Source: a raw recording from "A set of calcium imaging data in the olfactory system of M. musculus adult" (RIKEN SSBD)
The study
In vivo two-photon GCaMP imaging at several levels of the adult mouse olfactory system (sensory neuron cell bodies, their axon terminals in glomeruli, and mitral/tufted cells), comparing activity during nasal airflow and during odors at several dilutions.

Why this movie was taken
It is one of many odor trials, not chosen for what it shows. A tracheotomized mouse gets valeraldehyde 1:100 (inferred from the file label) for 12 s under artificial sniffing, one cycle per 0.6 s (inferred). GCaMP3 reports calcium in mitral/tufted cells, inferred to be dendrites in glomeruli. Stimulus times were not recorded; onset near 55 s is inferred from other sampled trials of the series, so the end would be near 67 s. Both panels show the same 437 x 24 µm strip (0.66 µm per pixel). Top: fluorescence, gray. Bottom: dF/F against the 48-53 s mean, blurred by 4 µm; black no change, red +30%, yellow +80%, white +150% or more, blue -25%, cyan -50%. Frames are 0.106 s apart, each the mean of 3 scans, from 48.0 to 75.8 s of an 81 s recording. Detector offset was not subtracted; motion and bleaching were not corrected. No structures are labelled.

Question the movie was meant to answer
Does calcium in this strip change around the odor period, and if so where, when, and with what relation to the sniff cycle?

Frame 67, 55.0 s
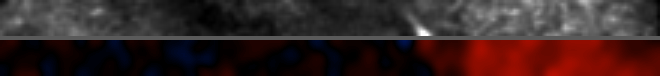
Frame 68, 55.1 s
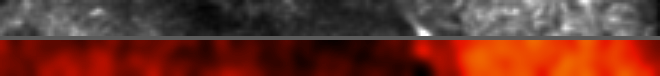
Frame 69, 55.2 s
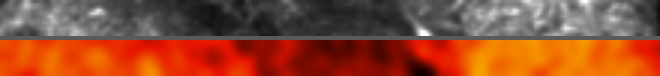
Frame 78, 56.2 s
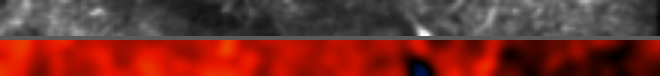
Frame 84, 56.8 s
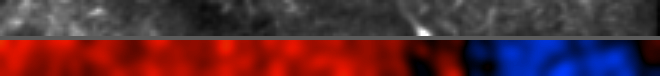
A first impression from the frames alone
One glomerulus switches from an odor burst to lasting suppression and stops responding even to airflow. Seen: calcium rises to about 60% above baseline from 55.0 s, holds without the expected sniff trough until 55.6 s, and is below baseline by 56.5 s. It then stays 20-28% below until 68.2 s, with only about a 1% ripple where airflow had driven swings of about 8% either way. The far neuropil keeps bursting with every sniff, so airflow continues. The summary records the same sequence in three further trials of this field. Known: suppressed mitral/tufted calcium is usually accompanied by reduced glutamate input (PMC8059884), whereas loss of output at high concentration in high-affinity glomeruli has also been explained by circuit inhibition (PMC11908152). Inference: a plateau that skips a trough and then falls silent would fit sensory axons driven into conduction or depolarization block, but presynaptic or dendritic inhibition fits as well.

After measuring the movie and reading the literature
Strong odor fires, then silences, one glomerulus
In all four trials with strong valeraldehyde, one smell-processing unit in a mouse's brain lit up for about a second, stayed below its resting level and almost stopped following the sniffs for the rest of the odor, and afterwards followed them at about twice its earlier strength.

The cause could not be tested here: no sensory axons, glutamate, blank or lower dilution were available. What follows concerns one glomerulus in four trials of the same field and odor.

A glomerulus is where axons from one type of sensory neuron meet the dendrites of output cells, the mitral and tufted cells. This one, about 109 um wide, follows each artificial sniff before odor. With strong valeraldehyde it brightens by 61% in the main movie, is below baseline 1.2-1.4 s later, and stays about 25% below, deeper than any pre-odor sniff trough. Its sniff ripple falls about tenfold in 4 of 4 trials, while the left glomerulus in the same frames more than doubles its own, so air was moving. From 68.2-68.4 s it recovers sniff by sniff to about twice its original ripple.

Some measurements narrow the first account. The burst skips a sniff trough in 3 of 4 trials; in trial 16 it declines at once. The small ripple left during odor has mostly the left glomerulus's phase and does not scale with this glomerulus's own ripple, which suggests haze. Its central third leans toward its own phase, so a few percent of true response may survive. I also withdraw one argument: silence outlasts the left glomerulus's response, but the middle region is still decaying when recovery begins, so timing does not exclude inhibition from neighbours.

Lateral drift, saturation and repeated frames do not explain it. Axial movement was not measured, but neighbouring structure is preserved and the left glomerulus changes the opposite way. Frames of 0.106 s cannot hide a 0.6 s rhythm that is plain before and after. The excerpt stops before the rebound ends.

The nearest opened paper, PMC11633753, reports burst, fall below baseline and delayed rebound in sensitive mitral/tufted glomeruli at strong concentration. It finds the adaptation in sensory terminals, shows that it survives block of presynaptic inhibitory receptors, and models it as depolarizing block. On that precedent I favour silent sensory axons at about 62%, with dendritic or lateral inhibition at about 24%. PMC8059884 supports reduced input, since suppressed output nearly always came with reduced glutamate.

Left as new is small: another odor, and near-loss of airflow tracking during suppression with an enlarged return. The known mechanism predicts it. The likely source paper (Iwata et al. 2017, inferred) could not be read, so it may already plot these trials. Imaging sensory terminals or glutamate across dilutions, with blanks, would decide.

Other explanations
1. Lateral or feed-forward inhibition of mitral/tufted dendrites (about 0.24, raised). For: left and middle regions are active throughout; PMC11908152 explains falling output by such inhibition. My earlier argument that silence outlasts the neighbours is withdrawn: it holds for the left glomerulus (near zero at recovery), but the middle region is still decaying, at +0.04 to +0.12 when recovery starts in 3 trials. In trial 20 recovery starts while the middle is still at +0.26, which speaks against the middle as the source, in one trial. Against: PMC8059884 found suppressed mitral/tufted calcium nearly always with reduced glutamate; PMC11908152 says its falls are not rapid adaptation.

2. Presynaptic GABA-B/D2 inhibition (about 0.06). Against: drugs did not remove the analogous adaptation in PMC11633753.

3. Receptor-level inhibition, or transduction adaptation alone (about 0.06). Against: strong initial excitation; adaptation alone does not readily give a fall below baseline.

4. Artefact (about 0.02). Against: checks and 4 of 4 trials.

Residual odor clearing through the excitatory range could contribute to the rebound under any of these; unresolved.

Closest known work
Nearest: PMC11633753 (passages opened). Same: urethane-anesthetized mouse, mitral/tufted GCaMP, strong odor, burst, below-baseline phase, delayed rebound; also shows it in sensory terminals, with drugs and a model. Differs: ethyl tiglate and hexyl acetate, GCaMP6f; in the passages read, no artificial sniffing and no test of airflow tracking during suppression.

PMC8059884 (passages opened): suppressed calcium accompanied by reduced glutamate; biphasic glutamate in 3.5% of pairs.

PMC11908152 (passages opened): non-monotonic glomeruli by inhibition, explicitly not rapid adaptation.

PMC13116878 (passages opened): airflow-evoked basal activity.

PMC4585128 (not opened): habituation from reduced peripheral input after 30 s odor.

PMC7335155 (not opened): antagonism in sensory neurons.

Left as new: another odor, and near-loss of airflow tracking with a doubled return.

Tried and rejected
- Lateral drift, saturation, repeated frames: rejected. Axial shift: not measured; disfavoured by preserved neighbouring structure and the neighbour's opposite response.
- Indicator saturation as cause of the flat burst: rejected, later peaks are higher.
- Loss of artificial sniffing: rejected, left glomerulus stays locked.
- Averaging: 0.106 s frames cannot erase a 0.6 s cycle, since the ripple is clear before and after and in the left glomerulus. Excerpting cannot create the drop; before 48 s and after 75.8 s were not seen, so the rebound's end is unknown. The strip could mix layers or units.
- 'Silence outlasts the neighbours' as evidence against inhibition: withdrawn.
- 'Trough skipped in every trial': narrowed to 3 of 4.
- Residual ripple as entirely haze: narrowed to mostly.
- Source paper in open PMC: not found.

